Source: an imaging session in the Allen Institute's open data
# Four of eight familiar pictures turn down most interneurons in a patch of visual cortex

Inhibitory neurons come in many types, so a mixed sample of them might be expected to disagree about which pictures they like. In this mouse they largely agreed. Of 536 interneurons in the upper third of a millimetre of primary visual cortex, 77% were more active during the same four photographs than during the other four. The other four pushed most of these cells below the activity they had in front of a blank screen. A small, mostly deeper group did the opposite.

The mouse supplied a natural control. After 22 minutes it stopped doing its task and doubled its running speed, and the interneurons went on dividing the pictures as before. In this patch of cortex, the sustained level of interneuron activity depended more on which picture was showing than on whether the animal was working.

## The circuit and the experiment

Other work has established the main cell types. Parvalbumin (PV) cells inhibit the cell bodies of pyramidal neurons. Somatostatin (SST) cells inhibit pyramidal dendrites and also other interneurons. VIP cells chiefly inhibit SST cells, and layer 1 has its own interneurons, which act on the tips of dendrites. Because interneurons inhibit one another, a stimulus that excites one type can quieten several others.

Here the calcium indicator jGCaMP8s was targeted to all inhibitory types in a five-month-old female mouse. Eight planes, each 400 µm wide and lying 32 to 322 µm deep, were imaged together about 9.5 times a second. They cover roughly layers 1 to 3. The cells' types are unknown, so every type assignment below is a guess. Activity is given as ΔF/F, the percentage by which fluorescence exceeds a cell's baseline, and differences are in percentage points.

The mouse was at a late stage of training in change detection. One of eight luminance-matched photographs flashed for a quarter of a second every 0.75 s, with grey in between. After a block of repeats, typically 9 s long, the picture changed, and a prompt lick earned water. The hour held 285 changes. Five minutes of grey screen came before and after it, and a 30-second film, shown ten times, ended the session. The mouse ran faster than 5 cm/s for 97% of the time, so everything here describes the cortex of a moving animal.

## Most interneurons share one ranking of the pictures

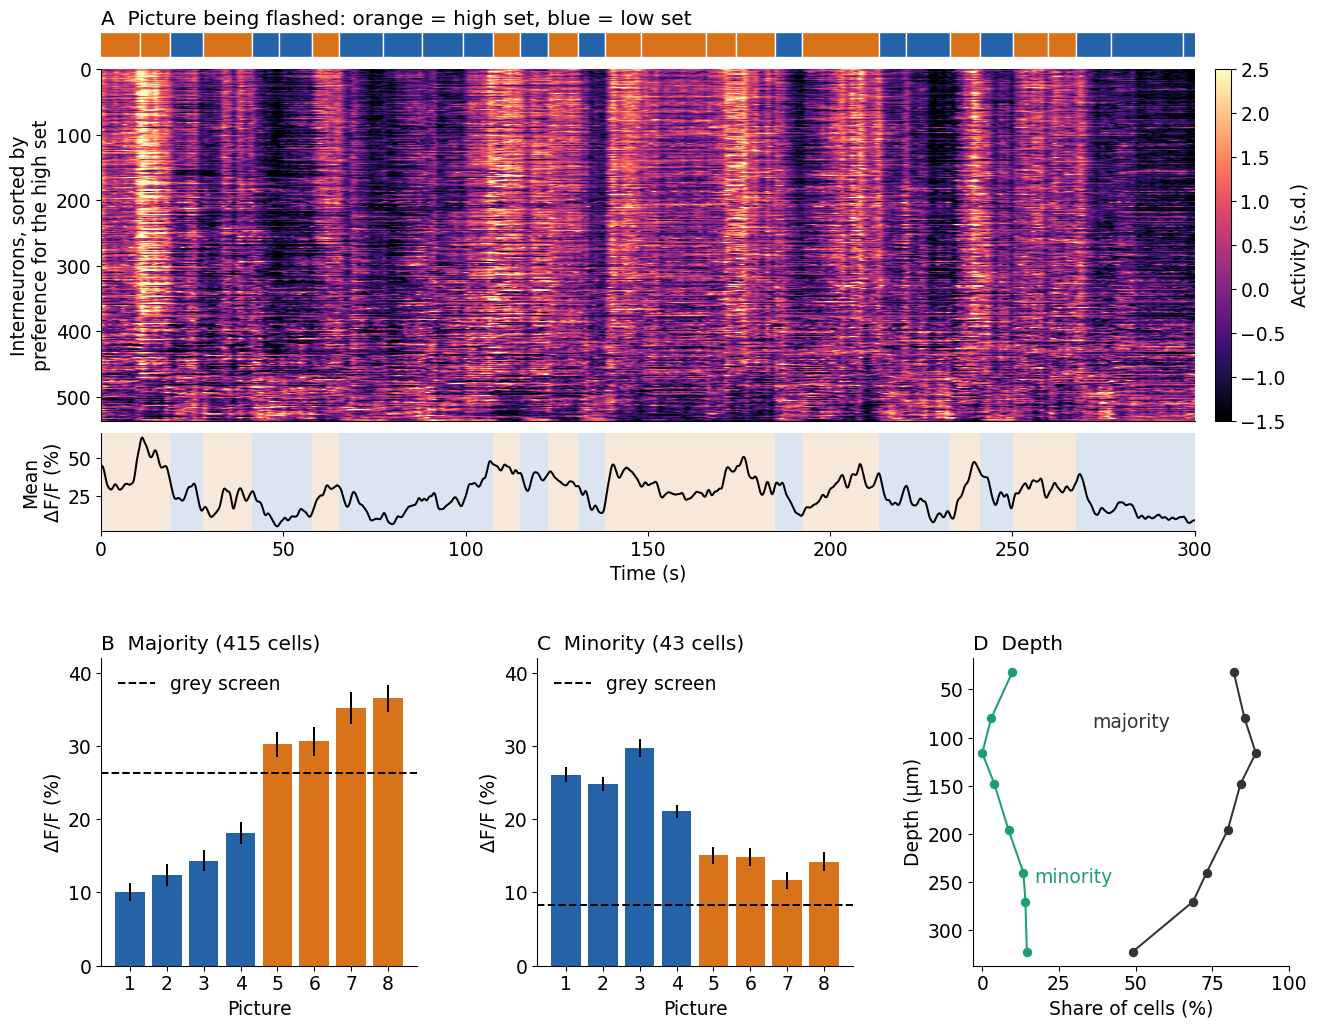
The population rose and fell together as the pictures succeeded one another (panel A). From the sixth flash of a block onward, it averaged 32% ΔF/F for four pictures, here called the high set, and 17% for the low set. Two independent halves of the blocks picked out the same sets. Shifting the picture sequence in time never produced a gap above 6 points. The sets are a convenient description of eight graded values, and need not reflect two discrete states.

In all, 415 cells significantly preferred the high set. I call them the majority. They made up 85% of cells above 150 µm and 49% at 322 µm (panel D). The population's difference between sets was just as large late in the grey gaps, although lingering calcium alone could bridge that half second.

The larger part of the effect was suppression. Majority cells averaged 26% on the prolonged grey screen, 33% during high pictures and 14% during low ones (panel B). In the ten minutes nearest each grey period, low pictures held 84% of these cells below their grey-screen level, while high pictures left the group close to it.

The agreement is partly open to optical contamination. The neuropil, the mesh of labelled processes around the cell bodies, also preferred the high set, and changes in blood volume could dim a whole field at once. The numbers above have part of the neuropil's light subtracted. Subtracting it in full still left 63% of cells preferring the high set and 13% the low. Dividing each cell's brightness by that of its surroundings cancels uniform dimming, along with real shared activity, and left 46% against 21%. The bias survives both tests, but its exact size is uncertain.

One possible mechanism is surround suppression. In other experiments, enlarging a stimulus reduces the inhibition that cortical cells receive as well as their excitation (Ozeki and colleagues, 2009; Adesnik, 2017). The low pictures may be those that put strong contrast in and around this patch's part of the visual field. The pictures were not available to check this.

## A deeper minority does the opposite

Forty-three cells, 8% of the sample, preferred the low set. They were quiet on the grey screen, at 8% ΔF/F, and rose to 14% for high pictures and 25% for low ones (panel C above). Cells picked out this way from half the blocks all leaned the same way in the other half. They formed 4% of cells above 150 µm and 14% below 200 µm, although six lay in the topmost plane. The neuropil's opposite preference tends to hide them: with none of its light subtracted, only 16 stood out, and neither group's share changed much with depth.

These could be SST cells, which respond strongly to large stimuli (Bugeon and colleagues, 2022) and prefer the high contrasts that suppress VIP cells (Millman and colleagues, 2020). In auditory cortex they also strongly inhibit layer 1 interneurons (Abs and colleagues, 2018). A few strongly driven SST cells could therefore turn down many interneurons above them.

If the minority controlled the majority from moment to moment, its chance surges should coincide with dips in the majority. With the picture accounted for, the two groups were nearly uncorrelated, but the value ran from about +0.6 with no neuropil subtracted to −0.4 with all of it subtracted. This session neither demonstrates an inhibitory link nor counts against one.

## A new picture first excites the cells and then sets their level

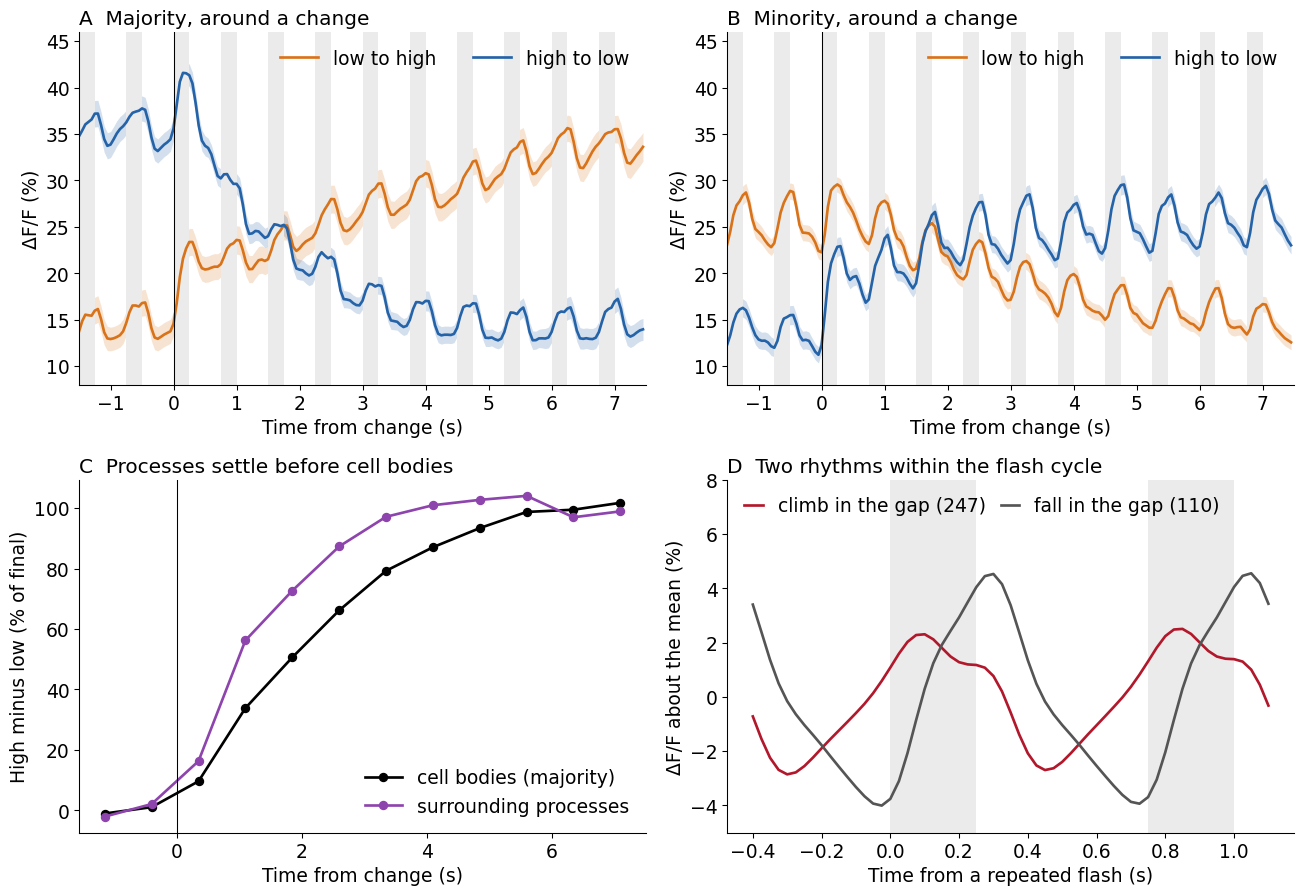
A change of picture produced a burst beginning about 50 to 60 ms after the flash appeared (grey bands mark flashes). The population rose by 7.6 points, three times the 2.5 points evoked by the preceding repeat. Three quarters of cells showed this enhancement, and only one showed the reverse. It was gone by the second flash. Adaptation of the inputs to the repeated picture is the usual explanation.

The burst did not foretell the level that followed. It was 7.8 points for low pictures and 7.4 for high ones. At 40 to 80 ms the low pictures were actually the stronger stimuli, by 1.6 points in the majority and 2.8 in the minority. The minority kept that preference. The majority reversed it from about 0.4 s, after the picture had left the screen. So the pictures that ended up suppressing most interneurons were those that drove them fastest, although much of this early lead came from the neuropil. That order fits fast excitation followed by longer-lasting inhibition or withdrawal of local excitation.

Majority cells then approached their new level with a time constant of 2.7 s (95% interval 2.0 to 4.3 s), so their calcium still reflected the previous picture several flashes later (panel A). The minority moved the opposite way at a similar pace (panel B). This looks like a memory, but part of it is probably slow calcium clearance, since the thin surrounding processes settled with a time constant of 1.3 s (panel C). If calcium in the cell bodies decays over 2 s, their firing switches mostly within the first flash. If it decays over half a second, firing itself takes about 1.7 s. The circuit probably changes level faster than its fluorescence does, by an unknown margin.

## Nearly half the cells climb between flashes

Within the flash cycle, 46% of cells climbed during the late part of the grey gap and peaked, on average, about 0.1 s into the next flash. Another 21% fell through the gap, rose with the flash and peaked near 0.3 s (panel D above). Climbing cells were somewhat commoner in the top three planes than below 150 µm, at 55% against 40%, but their share varied more than threefold among the deeper planes. With the neuropil fully subtracted, 38% of all cells still climbed.

VIP cells are known to ramp between familiar pictures in this task (Garrett and colleagues, 2020). Here the climb was too widespread to be attributed comfortably to VIP cells alone. It averaged 3.0 points after high pictures and 1.9 after low ones, a difference owed to just two of the low pictures. Recovery from suppression caused by each flash would explain this if those two suppress for longer. No flashes were omitted, so recovery cannot be separated from anticipation.

## The division outlasts the mouse's interest in the task

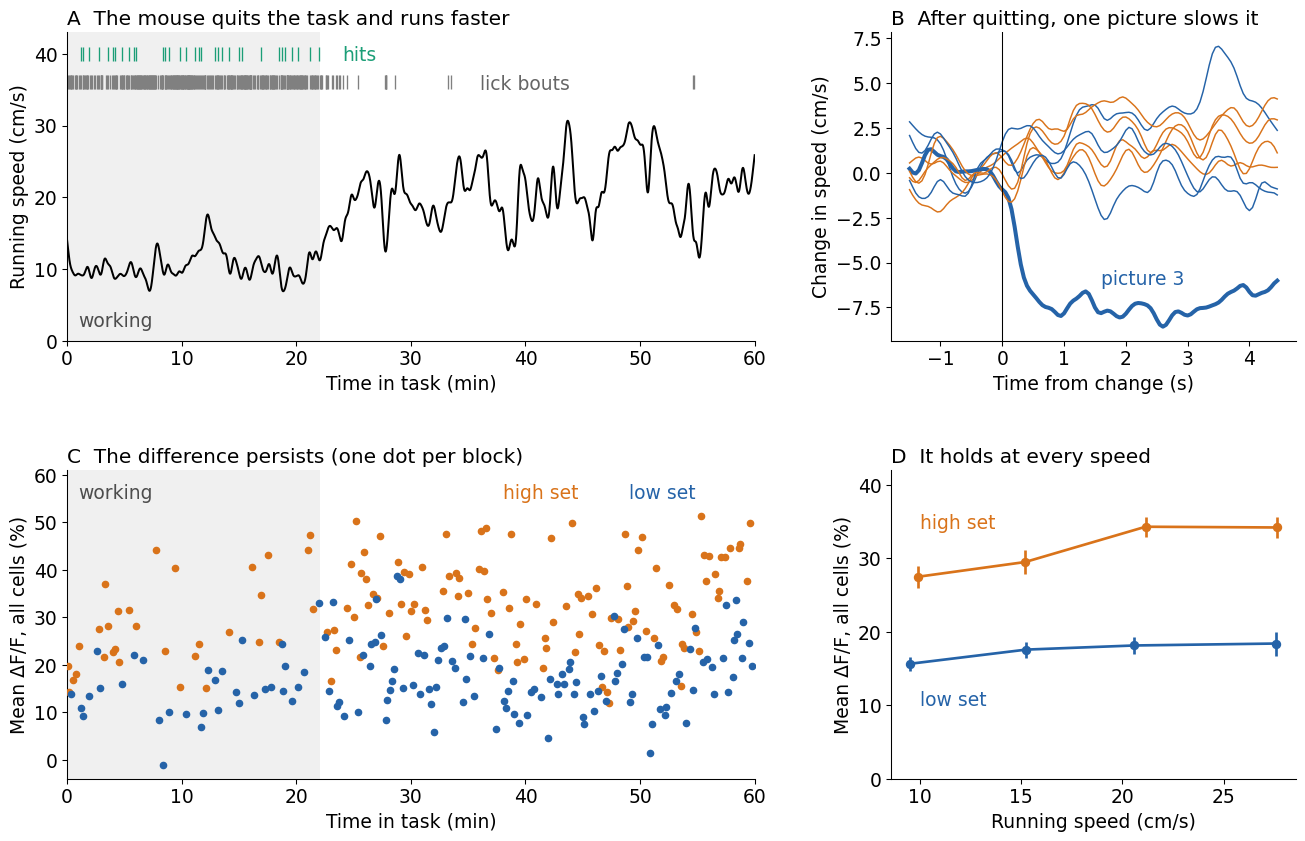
For 22 minutes the mouse worked, though impulsively. It caught 33 of 58 changes and also began licking on 15% of later repeats. It then caught none of the remaining 222 changes, and its speed rose from 10 to 21 cm/s (panel A).

The interneurons averaged 28% for high pictures and 15% for low ones while the mouse worked, and 33% and 18% after it quit (panel C). The gap held at every running speed (panel D). Picture identity predicted 43% of the variation in population activity across held-out blocks. Running predicted 6% and time in the session 3%. Licking and reward cannot be the cause, since both had all but ceased. Nor did the division have a clear bearing on performance: the mouse caught 14 of 27 changes to high pictures and 19 of 31 to low ones.

The burst at a change may have been more sensitive. Its excess over the preceding flash shrank from 6.5 to 4.6 points after the mouse quit, although time and speed changed along with engagement. During the working period it did not reliably distinguish hits from misses. Both signals therefore look mainly sensory, with at most a modest gain from attention.

The mouse had not stopped seeing. After it quit, one low picture made it brake on 24 of 25 appearances, by 7 cm/s on average, without a lick (panel B). No other picture did this. That picture was also the minority's strongest stimulus, which may mean it was especially salient. The braking does not explain the suppression. With that picture left out, speeds after quitting were 22 cm/s for the high set and 21 for the low, and the session's gap in activity was unchanged.

## The pictures move a pattern that is also present without them

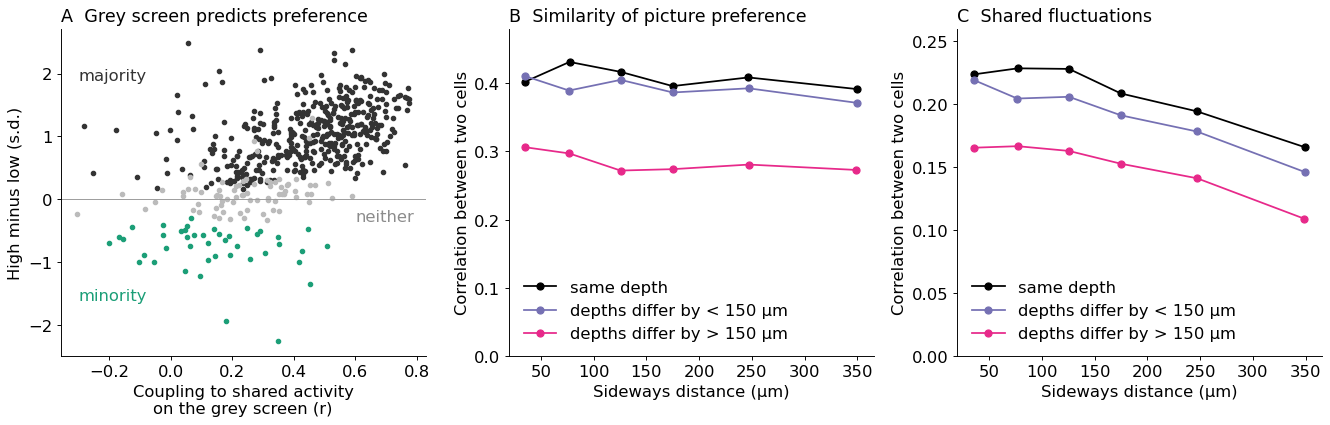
Interneurons fluctuated together even when the picture stayed the same. With the average visual responses removed, pairs correlated at 0.18, or 0.10 with the neuropil fully subtracted, against zero for time-shifted traces. A single pattern, in which 93% of cells moved in the same direction, carried 24% of this variability. Running and licking explained only about 5% of its fluctuations. Majority cells correlated with each other at 0.25, minority cells at 0.11, and mixed pairs at 0.02.

Much the same organisation was present with no pictures at all. Pairs that were coupled during the task were coupled on the grey screen (r = 0.73). The more closely a cell followed the population on the grey screen, the more it preferred the high set (r = 0.58; panel A). Differences in signal quality did not account for this. Cells lay along a continuum, and finer groupings carried over poorly from task to grey screen.

Picture preference hardly depended on sideways distance (panel B). Cells in one plane had equally similar preferences whether they were under 50 µm or over 300 µm apart, with correlations of 0.40 and 0.39, or about 0.25 for both with the neuropil fully subtracted. Cells separated by more than 150 µm in depth correlated at 0.28, mainly because deep cells agreed less with every partner. Agreement was 0.50 among cells above 150 µm and 0.22 among those below 200 µm, which resembled each other even less than they resembled the upper cells (0.29). Shared fluctuations faded gently with sideways distance, from 0.22 to 0.17 within a plane and from 0.20 to 0.13 between planes (panel C).

The upper interneurons thus act as a sheet at least as wide as the imaged field. My guess is that they share a source of drive, such as the pooled activity of nearby pyramidal cells, which both pictures and internal state can alter. Arousal remains a candidate. Cells that preferred the high set also tended to follow running speed more closely (r = 0.57), and no pupil measurement was available. If arousal is responsible, particular pictures must shift it within half a second, mostly without changing the mouse's speed.

## Each cell keeps a preference of its own

The shared ranking accounted for 65% of the reproducible differences between pictures, with every cell weighted equally. The remainder was highly informative. Nearly all cells, 98%, distinguished among the pictures, and the pattern across cells identified which of the eight had appeared on 95% of held-out first flashes, where chance is 12.5%. The population's mean level alone, even at the sixth flash, managed only about 20%.

These preferences lasted. Between the working period and the last 16 minutes of the task, 92% of cells kept their leaning toward one set, where the shared bias alone would give 77%. A cell's early and late eight-picture profiles correlated at a median of 0.77. With the shared ranking removed they still correlated at 0.60, against 0.01 for different cells. The single best picture was less secure. It stayed the same in 34% of cells, compared with 43% between equally sized samples from the late period alone. Most apparent switching therefore reflects noise among near ties, with a little real change or focal drift (4 to 14 µm) on top.

The individual part of the preference was weakly clustered, correlating at about 0.1 between neighbours and not at all beyond 300 µm. The neuropil had a much stronger gradient, so contamination may contribute. The probable basis of the individual preferences is that each interneuron samples its own lasting mixture of excitatory inputs.

## The film drives some cells harder than any photograph

The high set was far from the ceiling for some cells. During the film, 80 cells rose more than 30 points above the preceding grey screen, while 36 fell by as much. The recruited cells included 21 of 61 in the topmost plane and only 2 of 119 in the two deepest. Their median activity was 19% on grey, 19% for low pictures, 33% for high pictures and 73% during the film. It declined from 97% on the first showing to 68% on the tenth. These cells also responded well to photographs, reaching 44% for their best picture against 30% in other cells, but in nine out of ten the film did more.

Running was not the cause: the mouse slowed from 23 to 13 cm/s, and the rise was as large at matched speeds. Most of these cells, 58 of 80, belonged to the majority, so that group contains cells with quite different capacities. Layer 1 receives long-range input from other cortical areas and the thalamus, and motion or relative novelty might recruit those pathways. One film at the end of one session cannot separate these possibilities.

## What this suggests about the circuit

In this mouse, each familiar picture gave the interneurons a brief common push when it first appeared and then set a sustained level that most of them shared. The low pictures favoured a small, deeper group over a large, superficial one. If those groups are SST cells and their interneuron targets, a change of picture alters which cells supply inhibition to pyramidal neurons, and so where on those neurons it lands. Total inhibition need not fall, because a few cells can have a large output.

The particular four pictures may be specific to this spot in the visual map. That gives the account a test. A distant patch of visual cortex should divide the pictures differently if local image content is the cause, and identically if they act through the animal's arousal or through some property of the whole picture.

